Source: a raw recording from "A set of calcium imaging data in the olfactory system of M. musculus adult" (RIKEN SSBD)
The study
In vivo two-photon GCaMP imaging of sensory neurons, their axon terminals in olfactory bulb glomeruli, and mitral/tufted cells. The collection was made to compare activity during nasal airflow (natural breathing, artificial sniffing or continuous flow) with activity during odors at several dilutions.

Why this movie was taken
It is one recording of many, not selected for its content, from a series that also includes odor trials such as benzaldehyde. The stimulus here is an increase in nasal airflow (rates unknown) under artificial sniffing, inferred as one cycle per 0.6 s. The tissue is olfactory bulb glomeruli, with mitral/tufted dendrites inferred; genotype and GCaMP variant are not recorded. Both panels show the same 505 x 24 µm strip (0.66 µm per pixel, enlarged 3x). Top: gray fluorescence, fixed contrast, lightly smoothed. Bottom: dF/F against the mean of 36-41 s, blurred by 4 µm: black no change, red +30%, yellow +80%, white +150% or more, blue -25%, cyan -50%. The 253 frames, 0.111 s apart, each average 3 scans and cover 36.0-63.9 s of a 70 s recording. Stimulus times are not recorded; onset near 43 s is inferred from other sampled trials. Motion, bleaching and detector offset are not corrected, so drift or focus shifts can mimic dF/F changes.

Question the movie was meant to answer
Does fluorescence in this strip change when nasal airflow is increased, and if so where, when and in which direction?

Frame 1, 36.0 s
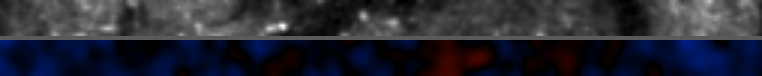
The strip crosses several olfactory bulb glomeruli, the relays where sensory axons expressing one type of odorant receptor converge onto the tufts of a few mitral and tufted cells. Here GCaMP probably reports calcium in those mitral/tufted dendrites. Known work shows how air alone could drive them: sensory neurons differ in mechanosensitivity according to their receptor, and airflow without odor activates sensory axons in about half of glomeruli (PMC13116878), so each inhalation can release glutamate there. Periglomerular and short-axon cells then shape the output through inhibition, so stronger airflow could excite some glomeruli and suppress others. The experiment raises the flow to ask which happens here.

For now the tissue is in its baseline state, with artificial sniffing presumably already running. Resting GCaMP fills broad patches of fine-textured neuropil, probably glomerular tufts, separated by dim gaps that may be blood vessels or glomerular borders. A few compact bright spots near the middle could be thick dendrites or small cell bodies. Calcium sits close to its reference level: the neuropil at the two ends is about 5% below the mean, and one central patch is above it by 5-9%. Because this frame belongs to the reference period, these differences could reflect spontaneous activity, the phase of the sniff cycle, photon noise or slight movement, and none can yet be called an airflow response.

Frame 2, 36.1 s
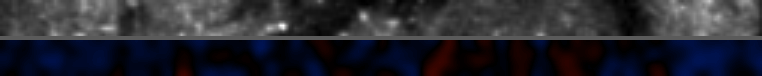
The glomeruli remain in their baseline state, with no coordinated rise or fall in calcium. The modest elevation in the central neuropil has shrunk and broken into small patches within 0.11 s, while weak patches have appeared in neighbouring neuropil. GCaMP signals usually take a few hundred milliseconds to decay as the indicator releases calcium and cells pump it out, so such quick reshuffling probably reflects photon noise or slight tissue movement more than dendrites switching on and off. This weakens the idea that the central patch was a spontaneous glomerular event.

The neuropil at the two ends of the strip stays slightly below its reference level in both frames, which could be a slow baseline fluctuation or a small focus offset. The interval covers only about a fifth of the inferred sniff cycle, so it cannot show whether calcium follows each inhalation.

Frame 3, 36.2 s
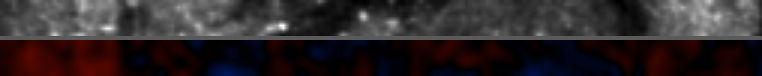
The glomerular neuropil at one end of the strip brightens as a unit, moving from about 3% below its reference level to about 8% above it within 0.11 s. The rise fills the patch and stops near the dim gap beside it, as expected if the mitral/tufted tufts of one glomerulus share a burst of sensory input. The neuropil at the opposite end also climbs, less far, from about 4% below to 3% above, while the tissue between them still shows only small, shifting patches.

GCaMP can rise this fast, so an inhalation during baseline sniffing could have driven both ends together. A brief focus shift is less likely, because the broad neuropil between them stays at its reference level and the bright structures barely move sideways. The quick reversal argues against my earlier suggestion of a slow baseline fluctuation at the ends. A sniff-locked signal should return about every 0.6 s, and a single rise cannot show that. It also comes well before the inferred airflow increase.

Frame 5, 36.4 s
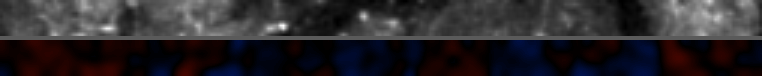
The end glomerulus holds its calcium rise for one more frame and then loses about two thirds of it. At 36.3 s its neuropil is evenly elevated, by about 9%, up to a sharp edge at the dim gap. By 36.4 s it is only about 3% above reference, in broken patches. The opposite end follows the same course more weakly, peaking near 5% and falling to about 2%, while the tissue between shows no comparable rise.

A brief rise and fall within one inferred sniff cycle fits a burst of sensory input after an inhalation, followed by calcium clearance. The neighbour across the gap does not join in, and the broad central neuropil stays at its reference level through both steps, which favours input to particular glomeruli over a uniform focus shift. Noise of a few percent still blurs the size of each step. A return near 36.8 s would support sniff locking.

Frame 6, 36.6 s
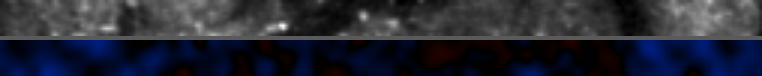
The neuropil at both ends of the strip returns to a calcium trough, completing a low-high-low swing in just under 0.6 s, about one inferred sniff cycle. The end glomerulus beyond the dim gap goes from about 3% above reference to 5% below across most of its width, and the opposite end falls just as far, from about 2% above to 7% below, in the same 0.11 s step. Because the reference averages over many sniffs, this dip probably marks the low phase between inhalations, when sensory input pauses and calcium is cleared, rather than active inhibition.

The broad neuropil between them takes no part, staying within about 1% of reference, and the tissue across the narrow gap dips by only about 3%. That gives no sign of lateral inhibition pushing neighbours in the opposite direction, and it makes a uniform breathing-related focus shift less likely. One swing cannot establish a rhythm; a renewed rise at both ends near 36.8 s is still the test.

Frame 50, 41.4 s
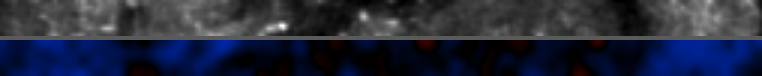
The glomeruli at both ends of the strip have been pulsing together throughout baseline sniffing, and calcium is again in a trough, about 8-11% below reference. The rise expected near 36.8 s came, and pulses have since returned every 0.60 s, typically swinging 10-18 percentage points from low to high. That regularity strongly supports sniff-locked input, presumably bursts of sensory transmission after each inhalation. The broad neuropil before the wide gap pulses by less than 1 point, and sideways tissue movement in step with the rhythm is only about 0.2 µm, so breathing-related movement is unlikely to produce most of it, although local focus changes are not excluded.

The tissue across the narrow gap pulsed weakly at first, by about 5 points, but since about 40.7 s it has stayed below reference, as it does through this last cycle. Its input may be weaker or its focus slightly different.

The far end, beyond the wide gap, reached 5-12% in earlier pulses and now peaks only near reference. Weaker input, bleaching or focus drift could explain this modest decline. It precedes the inferred airflow increase, so it is not evidence of suppression by airflow.

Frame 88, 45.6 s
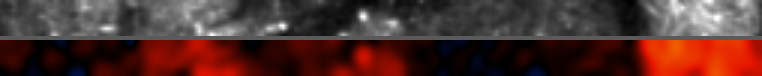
The glomeruli switch abruptly into a higher calcium state, as expected if stronger airflow drives more sensory input. The rise begins at about 43.8 s in the glomerulus beyond the wide gap, which climbs from about 3% below reference to about 70% above it in 0.3-0.4 s. The neuropil across the narrow gap and a compact central structure, perhaps a thick dendrite or cell body, follow within about 0.1 s, and the opposite end within 0.2 s. All peak on the second strong pulse, at 44.6-44.8 s: about 80% beyond the wide gap, 45% in the narrow-gap neuropil and central structure, and 27% at the opposite end.

The response is already easing. In the cycle ending at 45.6 s the strongest glomerulus swings from about 67% down to 36%, while the opposite end returns almost to reference. Pulses still come every 0.6 s, so stronger pulses ride on a raised floor, probably because calcium is not fully cleared between inhalations.

The broad neuropil before the wide gap gains only 2-4%, with no suppression. That selectivity, with sideways shifts below 1 µm, argues against focus drift as the cause. The timing fits the inferred flow step near 43 s, though no stimulus marker confirms it.

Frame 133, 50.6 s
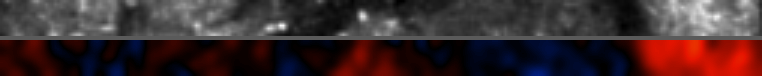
The raised calcium state is subsiding at different rates in different glomeruli, while the pulses continue every 0.6 s. The glomerulus beyond the wide gap remains most active, but its peaks have fallen from about 67% to 35% above reference and its low points from about 37% to 11-14%; the floor and peak fall by similar amounts, so each pulse stays about 20-25 percentage points tall. Most neuropil across the narrow gap has lost nearly all its response, although a band along one margin still held about 20-25% until 49.5 s, perhaps a separate dendrite or tuft, or a structure at the strip's edge moving slightly. The opposite end again swings from about 6% above reference to 8% below, as in baseline, while the compact central structure stays modestly elevated and pulses between roughly 5% and 18%.

Sensory neurons may be adapting to sustained flow, or periglomerular GABA may be reducing transmitter release from their terminals. If the flow step has already ended, however, this is recovery; without stimulus times these cannot be separated.

The broad neuropil before the wide gap now sits only about 1-2% below reference. Noise, slight bleaching or focus drift could account for so small a dip, so it is not convincing suppression.

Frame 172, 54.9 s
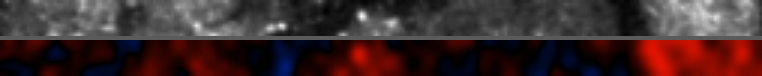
The active glomerulus beyond the wide gap has lost its raised calcium floor but keeps its sniff-like pulses. Its low point has fallen from 11-14% above reference to 1-5%, and its peak from about 35% to 17-21%. Calcium therefore now clears almost fully between pulses, although each pulse spans roughly the same range as before, close to 20 percentage points. Continued sensory adaptation or presynaptic inhibition could cause this, as could recovery after the flow step; its cycle still sits above the late-baseline one, so recovery is incomplete. A strip beside the gap stays about 15% elevated even at the trough, where slight movement of the edge may contribute.

The opposite end swings between about 2% above and 11% below, slightly lower than in baseline but with pulses of the same height. The compact central structure stays modestly elevated and keeps pulsing by about 8 percentage points, between roughly 9% and 18% in the latest cycle, so it still follows each sniff from a raised floor. A thick dendrite or cell body that clears calcium slowly could behave this way.

The broad neuropil before the wide gap is again within 1% of reference, which weakens both suppression and progressive bleaching as explanations for its earlier dip.

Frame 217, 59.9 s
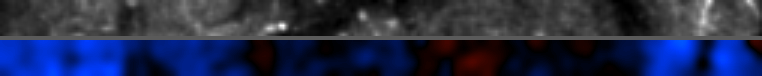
The raised calcium state ends, and the glomeruli at both ends sink below their baseline level. The glomerulus beyond the wide gap makes one last full pulse, to about 26% above reference at 55.6 s, then a smaller one near 10% at 56.0 s. It crosses reference at about 56.3 s and settles about 20% below by 57.1 s. The opposite end sinks more gradually, over about 2 s, to swing between about 15% and 23% below. Sniff-like pulses continue on the same 0.6 s cycle but shrink from about 19 to 5 percentage points in the first glomerulus and from 15 to 8 at the opposite end. Neuropil across the narrow gap falls to about 10% below, and the central structure loses its elevation, ending about 5% below.

The smaller pulses favour weaker sniff-driven input, either because the flow step ended and left adapted sensory neurons, or because periglomerular inhibition of their terminals outlasts it; altered sniff delivery is also possible. Losing part of the tonic, airflow-driven activity seen in other mouse bulbs (PMC13116878) would lower calcium below baseline.

A thin process inside the once-active glomerulus stays within about 5-10% of reference and stands out from the dimmed neuropil. In a benzaldehyde trial of this strip the same process emerges when this glomerulus dims after its response, so it marks low surrounding calcium better than drift into focus. The broad neuropil stays within about 2% of reference, which argues against bleaching. The deficit follows strong activation, so it is not clear evidence of direct airflow suppression.

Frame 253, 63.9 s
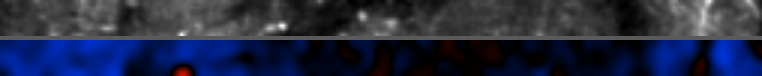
The end glomeruli remain below their baseline calcium state, but the once-active one beyond the wide gap is recovering slightly: its neuropil now cycles between about 9% and 19% below reference, up from 18-24% below at 59-60 s. The opposite end still swings between about 12-17% and 22-26% below, so it has hardly recovered. Pulses keep the 0.6 s cycle in both, but at about 6 and 9 percentage points they are little larger than just after the drop and well short of baseline. Each region falls within about 0.3 s and then begins to rise again, consistent with weak sensory input still arriving with each sniff. Slow recovery from sensory adaptation or waning presynaptic inhibition could produce the first glomerulus's gain.

A compact spot emerges at the strip's edge in the neuropil across the narrow gap. It brightens steadily over about 2.5 s from 61.3 s and does not follow the sniff cycle, so a structure drifting into view is at least as likely as sustained calcium in a small cell or dendrite. That neuropil remains only about 9-13% low, and the spot is confined to its margin, so it suggests a small local shift without explaining the deficit at both ends.

Overall, the movie supports a selective, transient increase, strongest beyond the wide gap, around the inferred flow step; direct airflow suppression remains unproven.

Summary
Olfactory bulb glomeruli pool sensory axons expressing one odorant receptor type onto mitral/tufted dendrites, where GCaMP probably reports calcium here. Mechanosensitive sensory neurons can make airflow itself an input. During baseline (36-43.8 s), the glomeruli at the strip's ends pulse together every 0.60 s, by about 10-18 percentage points. The broad neuropil hardly pulses, and sideways movement in step with the rhythm is only about 0.2 µm, which favours sniff-locked input over breathing movement.

At about 43.8 s the glomerulus beyond the wide gap rises by about 75 points in 0.4 s, peaking near 80% above reference at 44.6-44.8 s. The neuropil across the narrow gap and a compact central structure (both about 45%) and the opposite end (about 27%) follow within 0.1-0.2 s. The raised calcium then declines unevenly for about 11 s while pulses continue at the same rhythm, probably through sensory adaptation or presynaptic inhibition. After a last full pulse at 55.6 s, the first glomerulus crosses reference at about 56.3 s and is about 20% below it by 57.1 s. The opposite end sinks over about 2 s. Both ends still pulse weakly and are only slightly, if at all, recovered at 63.9 s.

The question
Partly answered. Fluorescence rises selectively around the inferred flow increase: strongly beyond the wide gap, moderately across the narrow gap and in the central structure, and weakly at the opposite end. The broad neuropil changes by at most about 4%. That neuropil can respond: in a benzaldehyde trial of the same strip it rises to about 140%, so its silence here is selective. The rise at 43.8 s and the loss of full pulses after 55.6 s suggest a flow step of about 12 s. The odor trial rises at 43.7 s and its pulses change near 55.7 s, which fits a shared schedule and makes the decline in between more likely adaptation than recovery, but no stimulus times confirm this.

A sustained fall, to 10-25% below reference, comes only after the raised state ends. Suppression during the raised flow is not established: no region falls clearly below its earlier baseline range, whereas the opposite end does fall by about 10-18% during benzaldehyde, so such suppression would be detectable. One trial without motion correction cannot prove causation.

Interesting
1. Calcium declines within the response while pulses keep about the same height (45.6-54.9 s). In the strongest glomerulus the floor falls from about 37% to 1-5% above reference, but pulses stay near 20 points. Glomeruli might adapt to sustained flow while still following each sniff. The decline is clear, its cause is not. In other work, blocking GABA-B receptors enlarged odor-inhalation-linked glutamate input to mitral/tufted dendrites without changing its timing (PMC8578712). Imaging sensory terminals and mitral/tufted dendrites together under that block would separate receptor adaptation from presynaptic inhibition.

2. The undershoot develops over about a second beyond the wide gap and about 2 s at the opposite end, with pulses shrinking to between a quarter and a half of their size during the flow response. In the odor trial the glomerulus beyond the wide gap also falls 20-25% below baseline once its own response ends, about 4 s later than here, and the same thin process emerges. That favours an after-effect of activity there over a chance focus shift, with moderate confidence. The cause remains open: adapted sensory neurons, lingering inhibition or altered sniff delivery. The opposite end does not undershoot after the odor, so its deficit is less secure. A calcium-independent reference fluorophore, recorded pressure and varied flow durations would test this.

3. Neighbouring regions differ in response size and persistence: most neuropil across the narrow gap fades by 50.6 s, the central structure stays modestly raised to about 55.6 s, and the glomerulus beyond the wide gap stays most active. Receptor types may differ in mechanosensitivity or local inhibition; airflow responses of sensory axons also vary between glomeruli in other work (PMC13116878). I am fairly confident in the difference. Repeated graded flow steps in receptor-identified glomeruli would test it.

